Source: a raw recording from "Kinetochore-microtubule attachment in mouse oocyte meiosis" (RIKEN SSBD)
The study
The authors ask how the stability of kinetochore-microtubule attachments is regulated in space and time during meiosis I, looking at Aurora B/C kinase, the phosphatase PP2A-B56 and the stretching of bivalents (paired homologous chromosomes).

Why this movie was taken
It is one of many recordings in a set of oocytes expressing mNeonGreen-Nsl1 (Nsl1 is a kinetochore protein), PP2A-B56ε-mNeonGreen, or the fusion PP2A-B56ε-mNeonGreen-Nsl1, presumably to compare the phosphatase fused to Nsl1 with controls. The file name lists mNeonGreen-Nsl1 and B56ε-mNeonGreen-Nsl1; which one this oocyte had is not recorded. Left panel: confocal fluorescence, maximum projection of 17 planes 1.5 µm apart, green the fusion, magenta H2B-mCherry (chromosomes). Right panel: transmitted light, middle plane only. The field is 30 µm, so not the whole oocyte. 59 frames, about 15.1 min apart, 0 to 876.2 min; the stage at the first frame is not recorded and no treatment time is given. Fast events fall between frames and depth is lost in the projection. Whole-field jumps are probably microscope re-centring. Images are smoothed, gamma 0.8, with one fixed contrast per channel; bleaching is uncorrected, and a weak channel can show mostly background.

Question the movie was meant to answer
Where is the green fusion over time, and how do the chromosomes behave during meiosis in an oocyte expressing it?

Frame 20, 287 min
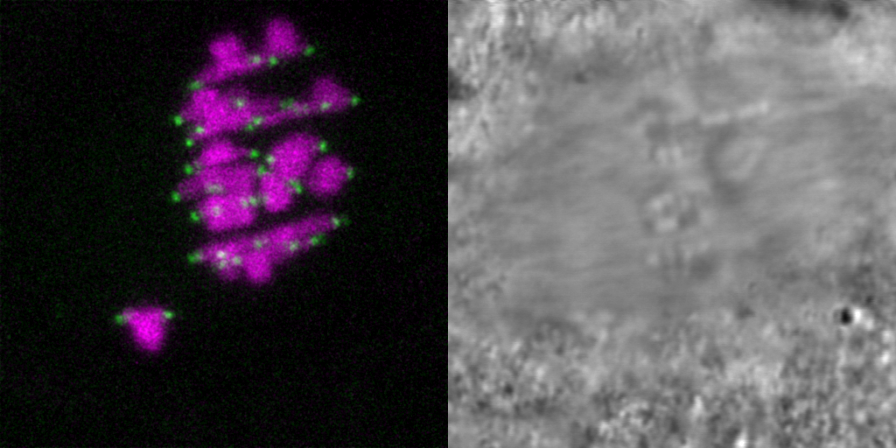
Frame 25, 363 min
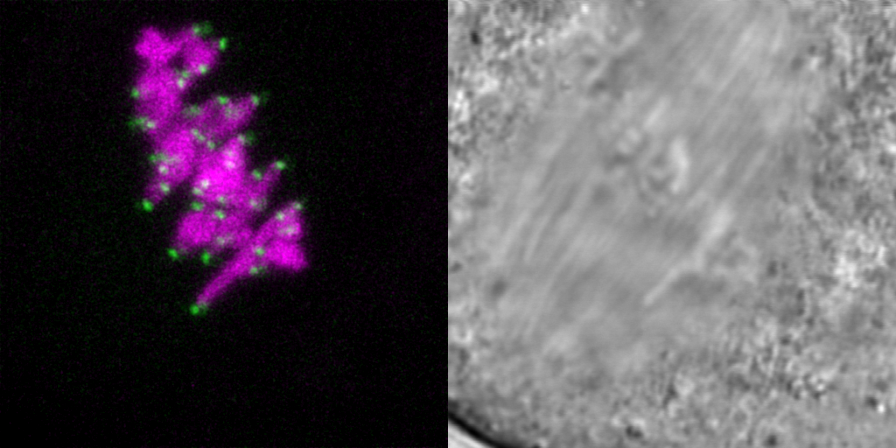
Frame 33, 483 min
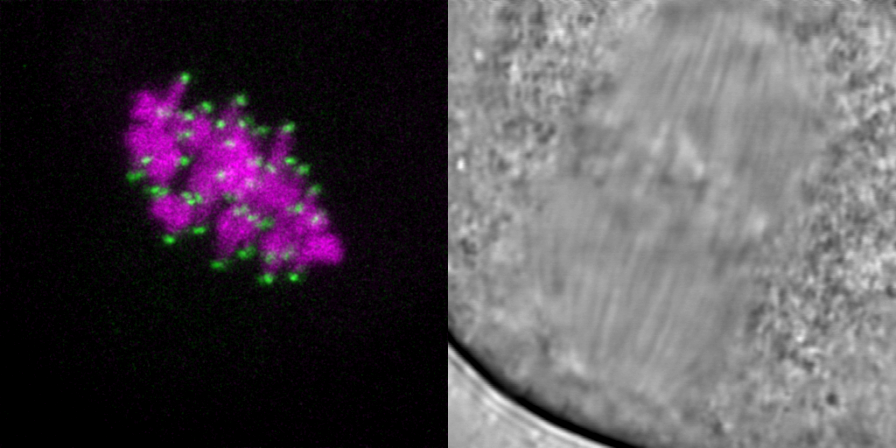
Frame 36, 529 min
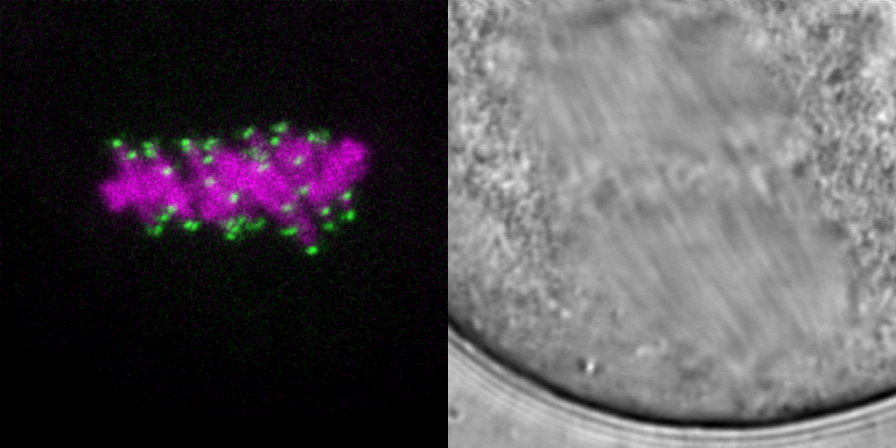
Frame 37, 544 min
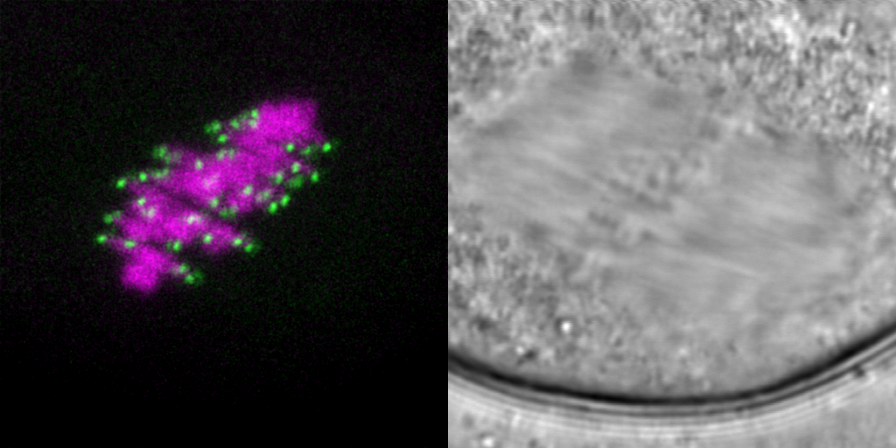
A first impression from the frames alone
The spindle turns about half a circle one way, then reverses and turns about half a circle back; only the second turn is shared by the oocyte margin. Seen in frames: the streaks and chromosome band turn in one direction from 287 to about 604 min (summed steps near 190°), then in the opposite direction from about 619 to 801 min (near 200°). The nearest margin moves only about 50° during the first turn but roughly 200° during the second. The large round body lies opposite the nearest margin both before it leaves view (about 317 min) and after it returns (about 740 min), so it serves as a rough cytoplasmic landmark. Inference: the first turn is mostly the spindle pivoting inside the cytoplasm, and the second is mostly whole-oocyte rolling with the spindle held in the cytoplasm. The earlier notes describe single turns but not this reversal or change of coupling. Actomyosin flow, loss or gain of spindle anchorage, or mechanical disturbance could cause it.

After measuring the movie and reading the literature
Undivided egg's spindle tips parallel, then turns back
In 1 of 4 filmed mouse egg cells, the only one that did not divide, the chromosome-carrying spindle pointed at the cell edge, swung to lie parallel to it, and then turned about 200 degrees the other way in step with the nearest edge; the flat images cannot say whether the whole cell rolled or the spindle travelled around the rim.

The test that would decide the main interpretation cannot be run: nothing in this movie marks the cortex or cytoplasm. Granule registration, the only substitute, failed even on still pairs. What follows is one oocyte of four.

Mouse meiosis I spindles normally migrate pole-first to the cortex and divide there. All three siblings separate their chromosomes; this oocyte aligns its chromosomes but shows no anaphase in 876 min.

The spindle axis, fitted from transmitted-light streaks, turns +172° between frames 20 and 41, then -218° to frame 53, close to what the first reader described. The coupling also differs as described: over 28-41 the spindle turns +137° and the nearest margin +3° net; over 41-53 they turn -218° and -192°. Step by step, the second-turn correlation is only 0.35 with all frames and 0.85 after leaving out three frames with poor margin fits.

The description needs changing. Before frame 28 no margin is visible. Relative to the cortex the first turn is about a quarter circle, from near radial to parallel, whatever radius is assumed, with an overshoot of up to 32°. The chromosomes approach the edge meanwhile, not quite steadily.

Projection and a single transmitted plane could have produced part of this. The largest step, frame 36 to 37, fits +39° or -144° equally well. In sibling L8 an end-on tilt changes the same angle by 40-50°. Against that, the main movie's streaks never lose coherence during the turn and red-channel registration agrees with most steps. Pure translation from re-centring cannot rotate an axis.

For the second turn, a round cell's nearest margin shows where the spindle sits, not whether the cell turned. The large body, offered as a landmark, is 22-24 µm from the edge, so it lies opposite the nearest margin in either case. Rolling and travel around the rim both fit; I lean to rolling by judgement. Causes are untested.

None of three siblings repeats the half turn and reversal. One shows a turn of about 53° while its round body moves only 20°, so smaller pivots are not special to this oocyte. Construct and date are unknown.

The record does not mention rotation; the paper was not found. Nearest in print are parallel spindles spinning round the periphery in PLK1-inhibited MII oocytes (PMC8448345). PMC8077531 says MI spindles do not rotate in metaphase. What is left as new is a radial-to-parallel tip in one undivided MI oocyte. A marked membrane, raw 3D stacks and shorter intervals would settle it.

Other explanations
Whole-oocyte rolling in turn 2 (reader's view): 55%. For: -218° spindle, -192° margin; body at -76° to -83° to the spindle axis over frames 48-53 while the spindle turns 64°, except -97° at frame 52. Against: none of these is a material mark.
Spindle travelling round the periphery, oocyte still: 35%. For: predicts the same geometry; the body's centre is 22-24 µm from the near margin, deep in the cell (oocyte radius 35-40 µm is established knowledge), so it lies opposite the nearest margin either way; such spinning is published in PLK1-inhibited MII oocytes (PMC8448345). Against: MI here, no drug recorded.
Turn 1 also whole-oocyte motion: about 15%. Against: margin +3° net versus spindle +137°. For: spin about the local margin normal or out-of-plane tumbling would escape this test.
Out-of-plane tilt or flip producing part of turn 1: about 25%. For: 36→37 unresolved; L8 shows tilt imitating 40-50°. Against: no end-on or low-coherence frame in main during turn 1.
Axis mis-following or re-centring: under 5%; translation cannot rotate an axis.
Dish movement: not testable.

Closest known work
Nearest: PMC8448345 (passages opened): in activated MII mouse oocytes with PLK1 inhibitor, 10/35 spindles failed to rotate and "engaged in a spin around the cell periphery". Same: spindle parallel to the cortex, turning with the rim. Differs: MII, drug, after anaphase onset. Left as new: the radial-to-parallel tip in undivided MI and the opposite sense of the second turn, in one oocyte.
PMC8077531 (passages opened): states that the mouse MI spindle does not oscillate or rotate in metaphase and migrates straight along its long axis. This oocyte is an apparent exception.
PMC6168559 (passages opened): describes perpendicular and cortical non-perpendicular MI spindles in untreated oocytes (midzone-cortex 7.1 versus 23.8 µm) and cites earlier reports of parallel MI spindles. Same: parallel, near-cortex MI spindles. Differs: no tracked turn in the passages read.
PMC9993042 (passage opened): actin over the proximal pole in MI, broad in MII. Context only.
PMC6959240 (abstract only): FMN2-driven MI migration.

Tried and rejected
Granule registration with the spindle masked, to separate rolling from gliding: peaks 0.12-0.16 and equally low in still pairs, so uninformative. Chromosome registration for polarity at 36→37: ambiguous. Margin refit at 48-50: still weak. Round body as landmark: too deep, opposite the nearest margin by geometry. Band axis alone: unreliable when the band is nearly round. Oocyte radius from arcs: different radii score alike, so not used. Stage offsets: not recorded, and rolling or gliding would need the same offsets. L8 as a second pivot: rejected as tilt.

